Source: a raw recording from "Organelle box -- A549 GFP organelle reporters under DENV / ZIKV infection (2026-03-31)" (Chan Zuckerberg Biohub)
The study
Live A549 human lung adenocarcinoma cells, each well carrying one GFP-tagged organelle marker, are imaged every 6 h on a spinning-disk confocal in two uninfected control wells, one Dengue-virus well and one Zika-virus well. The collection pairs organelle fluorescence with label-free phase. For this marker there are 9 Zika, 9 Dengue and 18 uninfected fields.

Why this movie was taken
It is one field of the Zika-infected well, D1, not chosen for what it shows. Left panel: GFP-tagged SEC61B, a marker for endoplasmic reticulum, as a maximum projection that may not span the cells' whole depth, shown with gamma 0.7 and fixed contrast; the brightest parts can saturate. Right panel: label-free phase of the same field, one plane. Scale 0.352 µm per pixel. Four frames, at 0, 6, 12 and 18 h after the first; virus was added a few hours before filming, exact time and dose not given. No channel reports which cells are infected. Cells can move, divide or detach unseen between frames. Bleaching, drift and focus are uncorrected. Fields of one well may overlap and are not independent replicates.
Question the movie can be used to ask: what, if anything, changes in the SEC61B signal and in the cells' number, shape and phase appearance over 18 h in a Zika-infected well?

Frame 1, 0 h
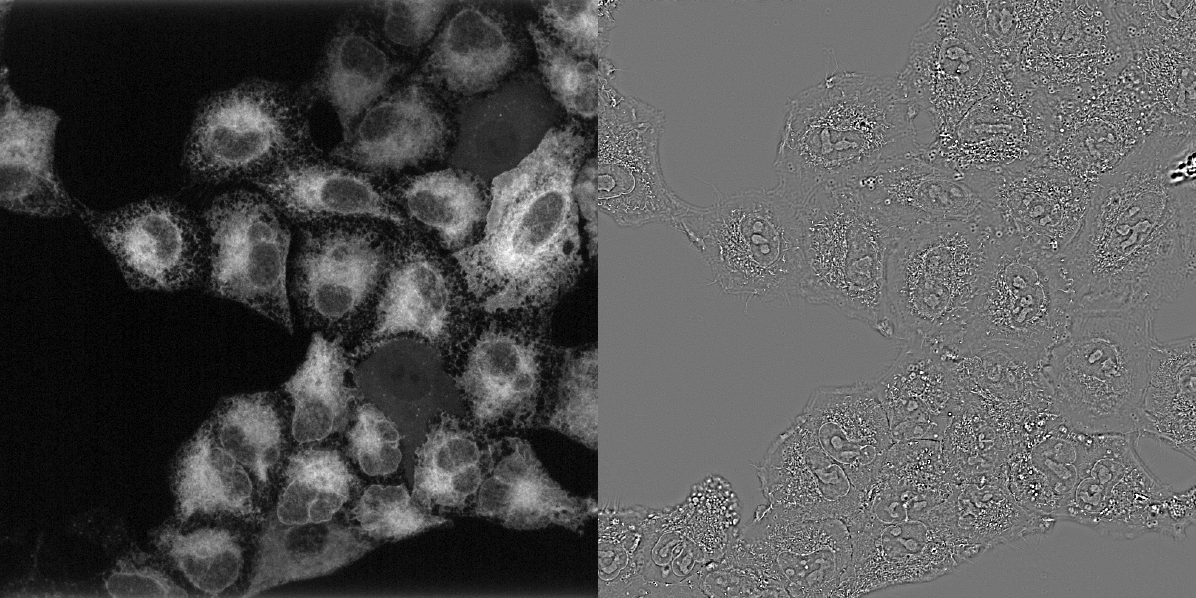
These A549 lung epithelial cells carry GFP on SEC61B, a tail-anchored subunit of the Sec61 translocon, through which new secretory and membrane proteins enter the endoplasmic reticulum (ER). The ER is continuous with the nuclear envelope, so the marker outlines nuclei as well as sheets and tubules. From other work, Zika virus inserts its polyprotein into ER membrane, partly through this machinery, and folds that membrane into replication compartments that often gather beside the nucleus. The movie can test whether the ER reorganises and whether cells survive.

At this first time point, already hours after virus addition, most cells look intact: they spread in a patchy epithelial sheet, with nucleoli and granular cytoplasm visible in phase. Their ER is dense around the nucleus and thins into a lacy peripheral network. Expression varies, with one large cell far brighter than its neighbours. Two dim cells have smooth, diffuse signal with no network, probably GFP not anchored in ER membrane.

Several nuclei are lobed or indented, some with dense ER in the hollow. Zika can produce this shape, but uninfected A549 nuclei are often irregular too, so it does not identify infected cells. One cell at the sheet's lower edge is packed with rounded vesicles and may be stressed, cause unknown.

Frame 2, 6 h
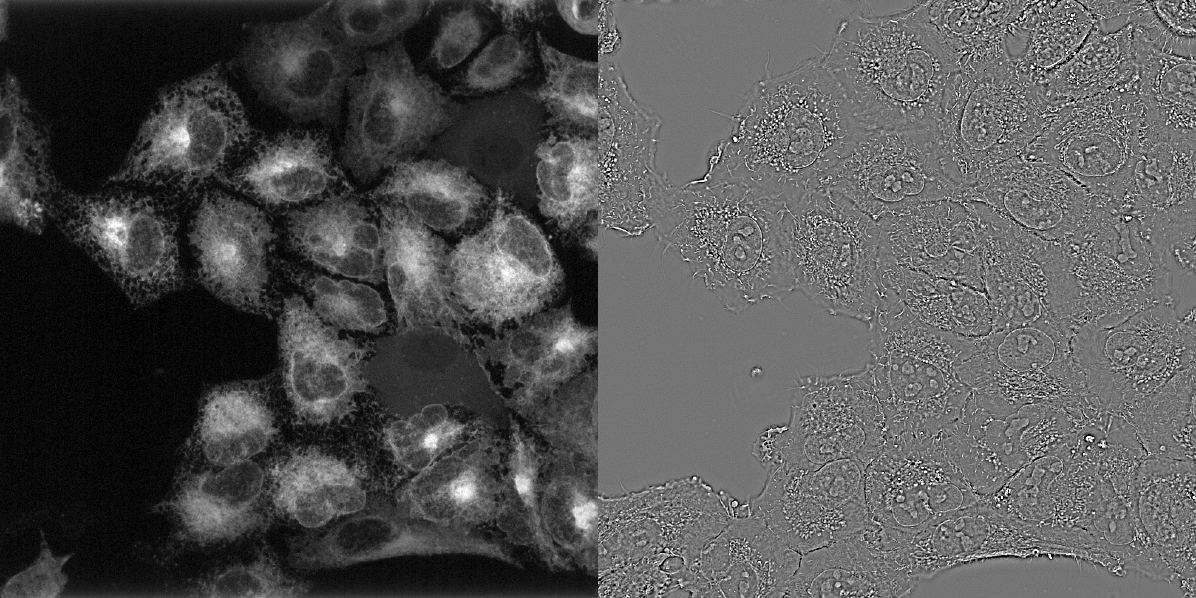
The ER is condensing beside the nucleus in a subset of cells. About ten now carry a compact SEC61B-bright focus, roughly 6–8 µm across and often in the hollow of an indented or lobed nucleus, and a few more have a softer one; at 0 h the perinuclear ER was dense but more evenly graded. Neighbours lack the focus, and most affected cells I can judge keep a lacy peripheral network, so ER is gathering locally rather than collapsing throughout the cell.

This fits Zika building replication compartments from ER at the cell centre: in astrocytoma cells infected ER compacts around the nucleus by 12 h and later gathers beside it, with the nucleus bent around it (PMC8699624). Infection is the probable cause, but the evidence at this hour is modest. The sharpest foci number seven here, against three at 0 h and two to four in uninfected fields at the same time. Without a viral marker, ER stacking or locally thicker cytoplasm in the projection remain possible for any one cell.

The cells remain spread, with nucleoli visible in phase; only one cell at the corner of the field stands up from the sheet. They have shifted and changed shape, so many cannot be matched one to one. The vesicle-packed cell is no longer recognisable at its earlier place, and its fate is unknown.

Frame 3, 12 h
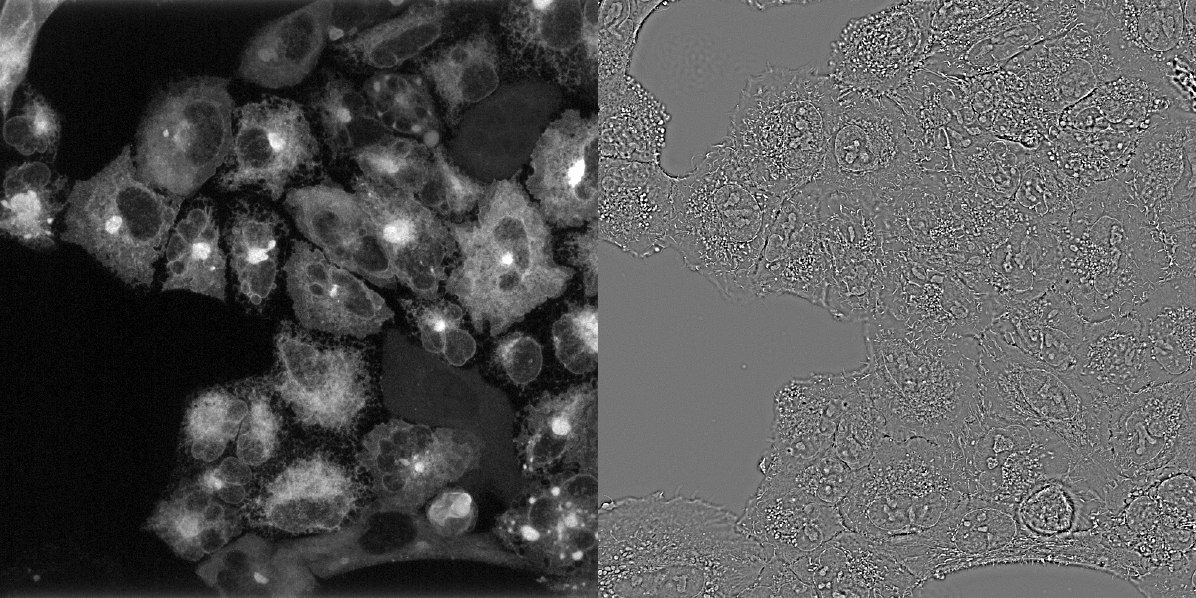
ER condensation has spread to most of the marked cells and sharpened. About two dozen cells now hold a compact SEC61B-bright body beside or in the hollow of the nucleus, where at 6 h about ten had softer foci. At least three cells, one each near the lower right edge, the left edge and the upper middle of the sheet, hold several bodies. This progression fits Zika drawing ER membrane into replication compartments and convoluted membrane. Uninfected fields at the same hour have almost none, so marker aggregation alone is a poor explanation, though virus-induced stress stacking could look similar. The diffuse, dim cells still lack foci, which argues against thick cytoplasm alone.

Several cells with foci now have a smoother, less lacy ER outside them. Their nuclei remain dark, so the GFP is probably still largely membrane-bound. Some uninfected cells have equally smooth ER, so smoothness by itself does not mark infection. A few neighbours keep a network without a focus, perhaps uninfected or at an earlier stage.

Many nuclei look deeply lobed around the foci. Zika-induced ER bodies can bend the nucleus into a bean shape (PMC8699624), but deep lobes also occur in uninfected cells here. One cell has rounded up, filled with dense, folded SEC61B membrane; it shows no chromosome plate in phase, so stress or early death is likelier than division. Most cells remain spread, so ER remodelling precedes any widespread cell loss.

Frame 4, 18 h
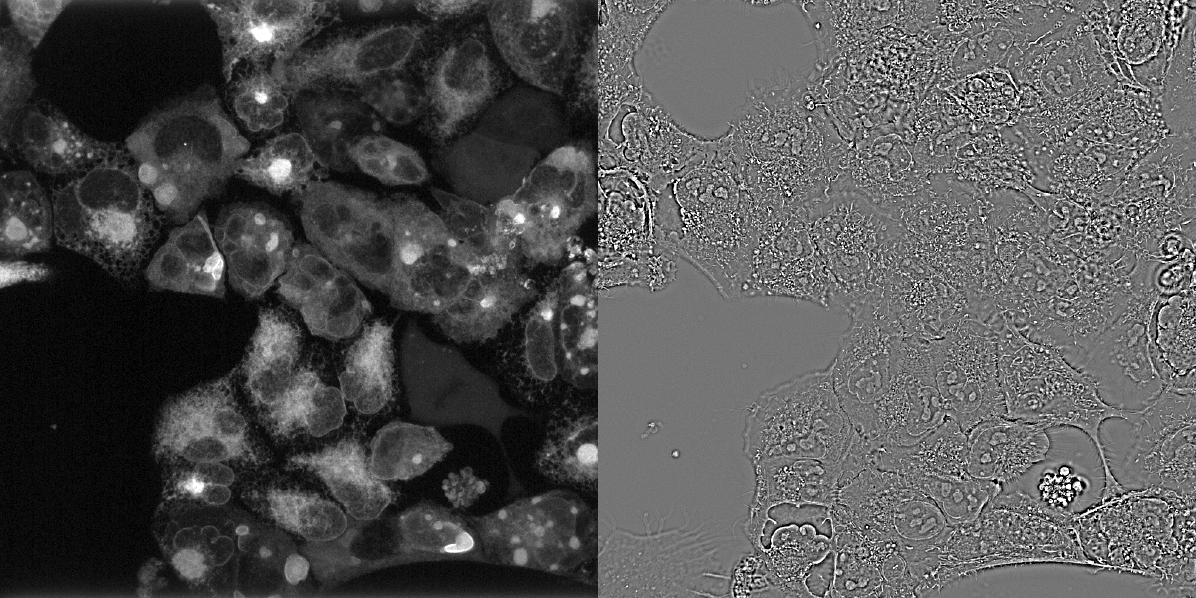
The infected-well culture now shows its first clear cell death, while ER remodelling continues unevenly. A cluster of small SEC61B-positive spheres, about 15 µm across and beaded in phase, sits in cleared space, probably an apoptotic cell. Its origin is uncertain. It lies about 10 µm from where the rounded cell sat at 12 h, but so does a spread cell with a very bright crescent of membrane, which resembles the dense folded membrane in that rounded cell; either could be its successor. The neighbouring diffuse, dim cell has drawn in, leaving thin strands across the gap. More membrane fragments lie among cells near the right edge and over the central group. Zika can kill cells, but occasional death also occurs without infection.

Many survivors carry rounded SEC61B bodies, about 3–12 µm across, and several hold multiple bodies as well as, or instead of, one juxtanuclear focus. The ER outside is smooth and dimmer in the central group. Typical cell brightness has fallen by about a fifth since 0 h, against a few per cent in two uninfected fields, so bleaching alone is an unlikely cause, though focus could contribute; ER may be dispersing or concentrating into the bodies. A cell group below centre still has lacy ER without compact foci, so remodelling is not universal; those cells may be uninfected or at an earlier stage. Most cells remain spread, so the sheet has largely survived so far.

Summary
These A549 cells carry GFP-SEC61B, a translocon subunit that marks the ER and nuclear envelope. In other work, Zika makes its proteins at this membrane and remodels it into replication compartments beside the nucleus (PMC7708840, PMC8699624). At 0 h, hours after virus addition, most cells had dense perinuclear ER grading into a lacy periphery. By 6 h, about ten had a compact bright focus beside the nucleus. By 12 h, about two dozen held sharper bodies, often beside deeply lobed nuclei, and several had lost the lacy texture outside them. By 18 h, several carried multiple rounded bodies, many in smooth, dim ER, while a group below centre stayed lacy, mostly without foci. A beaded cluster of membrane spheres at 18 h was a dead cell; a rounded cell at 12 h may have been its source, but it may instead have respread nearby. More debris lay near the right edge. Most cells stayed spread, so ER remodelling preceded any widespread death. The sequence suggests that infection progressed unevenly, but infection of individual cells was not measured.

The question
Yes for SEC61B, partly for the cells. By a strict contrast criterion, sharp ER foci number 3, 7, 31 and 41 at the four times. Three uninfected fields from two wells stay between 1 and 6 throughout; another field of this Zika well rises from 2 to 33 and a Dengue field from 0 to 20. The foci therefore accompany infection at the level of wells and are not specific to Zika, though each virus has only one well and no infection marker. Smooth ER and lobed nuclei also occur in uninfected cells, so their apparent rise is not established. Typical cell brightness falls by about a fifth, against a few per cent in two uninfected fields. Phase shows mostly spread cells, one rounded cell at 12 h and fragmented remains at 18 h. The area covered by cells grows from about 71% to 83%, so there is no large net loss, but movement across the field edges prevents a reliable count.

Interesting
1. ER bodies sit in nuclear hollows, especially at 12 h. In A549 cells Zika replication vesicles and modified ER cluster at the microtubule-organising centre like an aggresome (PMC13288479), and compact Zika ER can bend the nucleus (PMC8699624); yet another study found that the compartments move inward without microtubules (PMC10754076). The lobes may also come first, since uninfected nuclei are often lobed. The association is fairly sure, its cause is not. Test with viral NS3, double-stranded RNA and centrosome staining, electron microscopy and frequent imaging.

2. Cells tend to show one focus first and several bodies later. Other work describes the reverse, scattered ER clusters merging beside the nucleus (PMC10754076), so late bodies may be new sites, fragments of the first or stress-related membrane. I am moderately sure of the order, since cells were not all tracked. In the central group the ER is smooth and dim and borders blur, but a thin seam remains between two cells, which argues against their fusion. Test with imaging every few minutes, a second ER marker, photobleaching and a plasma-membrane dye.

3. Lacy cells cluster at 18 h, and the diffuse, dim cells lack foci throughout. The cluster could reflect later infection, shared lineage or local interferon protection; RIG-I sensing protects A549 cells from Zika-induced apoptosis (PMC7349056), which could also help explain the sheet's survival. The dim cells probably lack ER-anchored marker. I am unsure. Test with viral antigen, an interferon reporter and lineage tracking.

